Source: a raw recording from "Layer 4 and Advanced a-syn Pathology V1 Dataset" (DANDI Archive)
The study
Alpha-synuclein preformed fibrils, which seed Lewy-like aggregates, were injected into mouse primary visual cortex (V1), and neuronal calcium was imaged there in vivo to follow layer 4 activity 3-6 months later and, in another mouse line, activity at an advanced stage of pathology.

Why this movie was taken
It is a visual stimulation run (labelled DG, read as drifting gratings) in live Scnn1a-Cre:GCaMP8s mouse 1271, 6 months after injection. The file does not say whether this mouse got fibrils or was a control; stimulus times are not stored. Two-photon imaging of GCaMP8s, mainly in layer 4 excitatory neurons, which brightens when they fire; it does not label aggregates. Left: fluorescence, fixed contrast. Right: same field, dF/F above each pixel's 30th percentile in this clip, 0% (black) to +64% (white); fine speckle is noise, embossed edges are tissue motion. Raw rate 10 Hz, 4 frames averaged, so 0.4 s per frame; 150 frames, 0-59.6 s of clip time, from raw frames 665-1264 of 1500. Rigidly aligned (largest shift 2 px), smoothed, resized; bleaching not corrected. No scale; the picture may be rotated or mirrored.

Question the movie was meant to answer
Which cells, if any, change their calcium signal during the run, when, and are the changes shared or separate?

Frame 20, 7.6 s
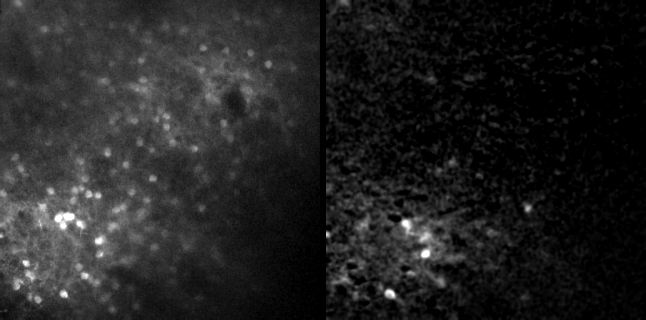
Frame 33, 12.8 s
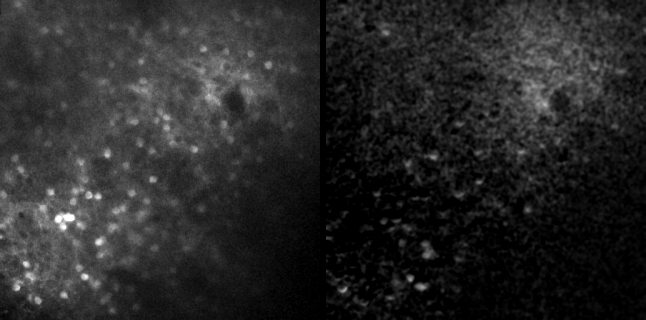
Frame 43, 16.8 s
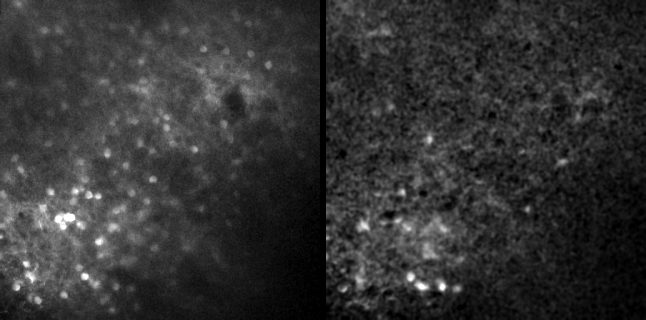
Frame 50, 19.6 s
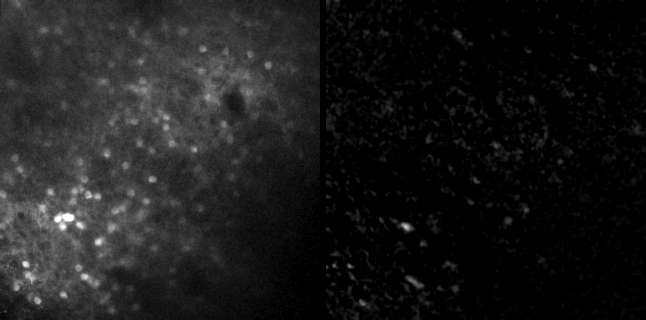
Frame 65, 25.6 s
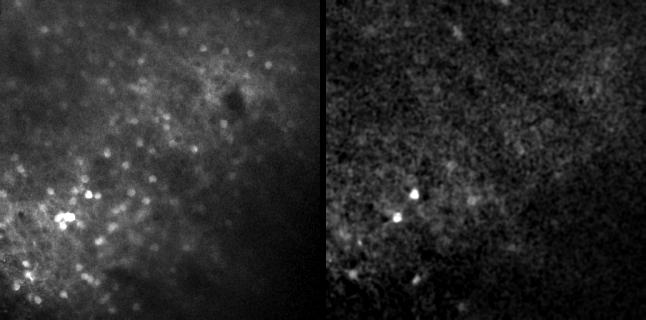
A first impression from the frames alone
One distant neuron seems to fire as the field-wide 4 s signal falls, and keeps that phase when the field skips a low. Seen: the cell has strong episodes near 26.4, 38.4-38.8 and 58.4 s. The contact sheets also show a weaker signal at the same place at 6.8 and 47.6 s. The three strong onsets are separated by about 12 and 20 s, both multiples of the 4 s beat. They fall when the field is dropping or due to drop, whereas the neuropil peaks 1-2 s earlier. At 38.4 s the field stayed high and skipped its low, yet the cell fired near its usual phase. Inference: this may be a neuron driven by grating offset or by a late grating phase, or one released as shared inhibition wanes, and it is paced independently of whatever moves the field. The earlier notes say single somata follow the beat weakly at most; this cell may be an exception. Five events, chosen after looking, are few, and a falling background makes any cell easier to see.

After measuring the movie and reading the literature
One visual neuron fires late in each cycle
During a repeating 4-second rhythm that is probably the visual stimulus, one of 138 measured spots in a mouse visual-cortex movie lit up five times in a minute, each time about one to two seconds after the field's usual peak, but five events are too few to say why or to rule out chance.

The test that would settle this, alignment to real grating times over all 1500 raw frames, cannot be run: stimulus times are not stored and the clip holds 600 raw frames. What follows concerns one cell and five events.

The events are real. At 6.4, 26.4, 38.4, 47.2 and 58.4 s a compact soma brightens with ordinary image shifts. Three of five exceed 3 SD without background subtraction, so a dropping background did not create them.

The field beats at 4.0 s. On the raw frame clock its peak falls at a similar phase in six movies from four mice (R=0.80, p=0.016), though three share a mouse and the period is known only to within about 0.1 s. A timer tied to acquisition, hence the grating trial, is the likely cause; this is inferred. The beat scales with fluorescence, against additive screen light.

Four of five onsets fall at 2.4 s of the cycle and one at 3.2 s. Shifting each trial independently gives p=0.0025-0.0035, surviving correction over 138 cells and removal of any single event. Against this, onset-only p varies from about 0.01 to 0.10 with threshold, is 0.06 in four of five leave-one-out cases, and a 2.9 s period fits slightly better. The cell is silent in most cycles.

It is not exceptional in being locked: 61-78 of 138 cells are, some perhaps through residual neuropil. Three locked cells lag by more than 0.8 s, against at most 2.1 expected by chance, so lateness is not shown to be a class here. The target's lag is 1.1 s after neuropil correction but 0.77 s in raw fluorescence. In other movies late cells appear after correction in five of five, but three or more stay late in raw signal in only two.

Processing matters. Averaging four raw frames sets timing to 0.4 s; the excerpt limits the cell to five events; neuropil subtraction lengthens the lag; one optical plane cannot fully exclude out-of-focus signal. None of these readily makes a compact soma flash at these times.

Best reading: a neuron responding late in some trials (about 60%), with chance phase agreement the main rival (35%). Offset, late grating phase and slow onset are not separable. At 38.4 s it fired while the field was not falling, which speaks against release by the falling field, in one cycle. Orientation selectivity is untested, and the trials in which it fired share no population pattern.

No source paper was found. The nearest known result is late-spiking V1 neurons after grating flashes (PMC4537103); what remains new is one example in a different line and layer, with no testable fibril link.

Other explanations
1. Chance phase agreement of a spontaneously active cell chosen after looking. FOR: 5 events, leave-one-out p 0.06 in 4 of 5, 3 late cells against <=2.1 by chance. AGAINST: trial-shift test survives FDR over 138 cells. About 35%.
2. Late ON response, slow cell or late drift phase. FOR: indistinguishable from offset without stimulus times; raw lag only 0.77 s. About 30%, within the 60% for stimulus-locked and late.
3. Release from shared inhibition as the field falls. FOR: 4 of 5 onsets on a falling field. AGAINST: 38.4 s event without a fall (1 cycle), many falls without an event. Inhibition is not imaged. About 5%, within the 60%.
4. Detectability or over-subtraction artefact for the events. AGAINST: 3 of 5 are >3 SD in raw fluorescence, raw core p=0.010. FOR: subtraction moves the lag from 0.77 to 1.1 s, so it exaggerates lateness. Events as artefact <3%.
5. Motion or focus. AGAINST: ordinary shifts at events, no clear 4 s pattern in shift, one soma only. <3%.
6. Fibril effect. Cannot be tested: group unknown, aggregates unlabelled.

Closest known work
Nearest: PMC4537103 (opened). In awake mouse V1 L2/3, a brief grating flash gives early (<0.3 s) and late (0.4-2 s) responses; late-spiking neurons are the more numerous (36 late, 11 early). Same: separate late-responding V1 neurons after gratings. Differs: flashes at 8-10 s intervals, L2/3, electrophysiology. Left as new: only one example in a layer-4-targeted GCaMP8s line during a 4 s gratings run, without known stimulus times.
PMC9072422 (opened in passages): V1 ON, OFF and ON/OFF kernels; OFF cells are 55%. Same: decrement-driven cells are common. Differs: luminance patches, not grating offset.
PMC7092962 (passages): drifting gratings down to layer 4; passages read do not treat offset timing.
PMC8643497 (passages): cortical calcium imaging after fibril seeding; no grating-phase result in passages read.
PMC11039481 (passages) and PMC10684504 (passages): V1 grating responses; no offset-cell result in passages read.

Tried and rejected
Falling background, motion and additive screen light were tested as causes of the events or beat and rejected. A fixed 8-trial stimulus order (6.4/38.4 and 26.4/58.4 s are 32 s apart) was tested by trial-to-trial population correlation: lag 8 gave p=0.073 here and 0.08-0.69 elsewhere; not supported. Nominal low p values at lags 1 and 4 (main) were not interpreted, because baseline filtering and slow activity distort short lags and many lags were tested. No shared population state in event trials was found. Re-finding the cell failed. Positive control for the locking test: the field itself (p=0.0002) and many cells pass. Late cells as a distinct class in this movie: 3 against <=2.1 by chance, not supported. In rec_16238761, 12 of 13 corrected late cells lose that label in raw fluorescence, so neuropil correction inflates lateness there; conversely raw signals are pulled toward the field's phase.

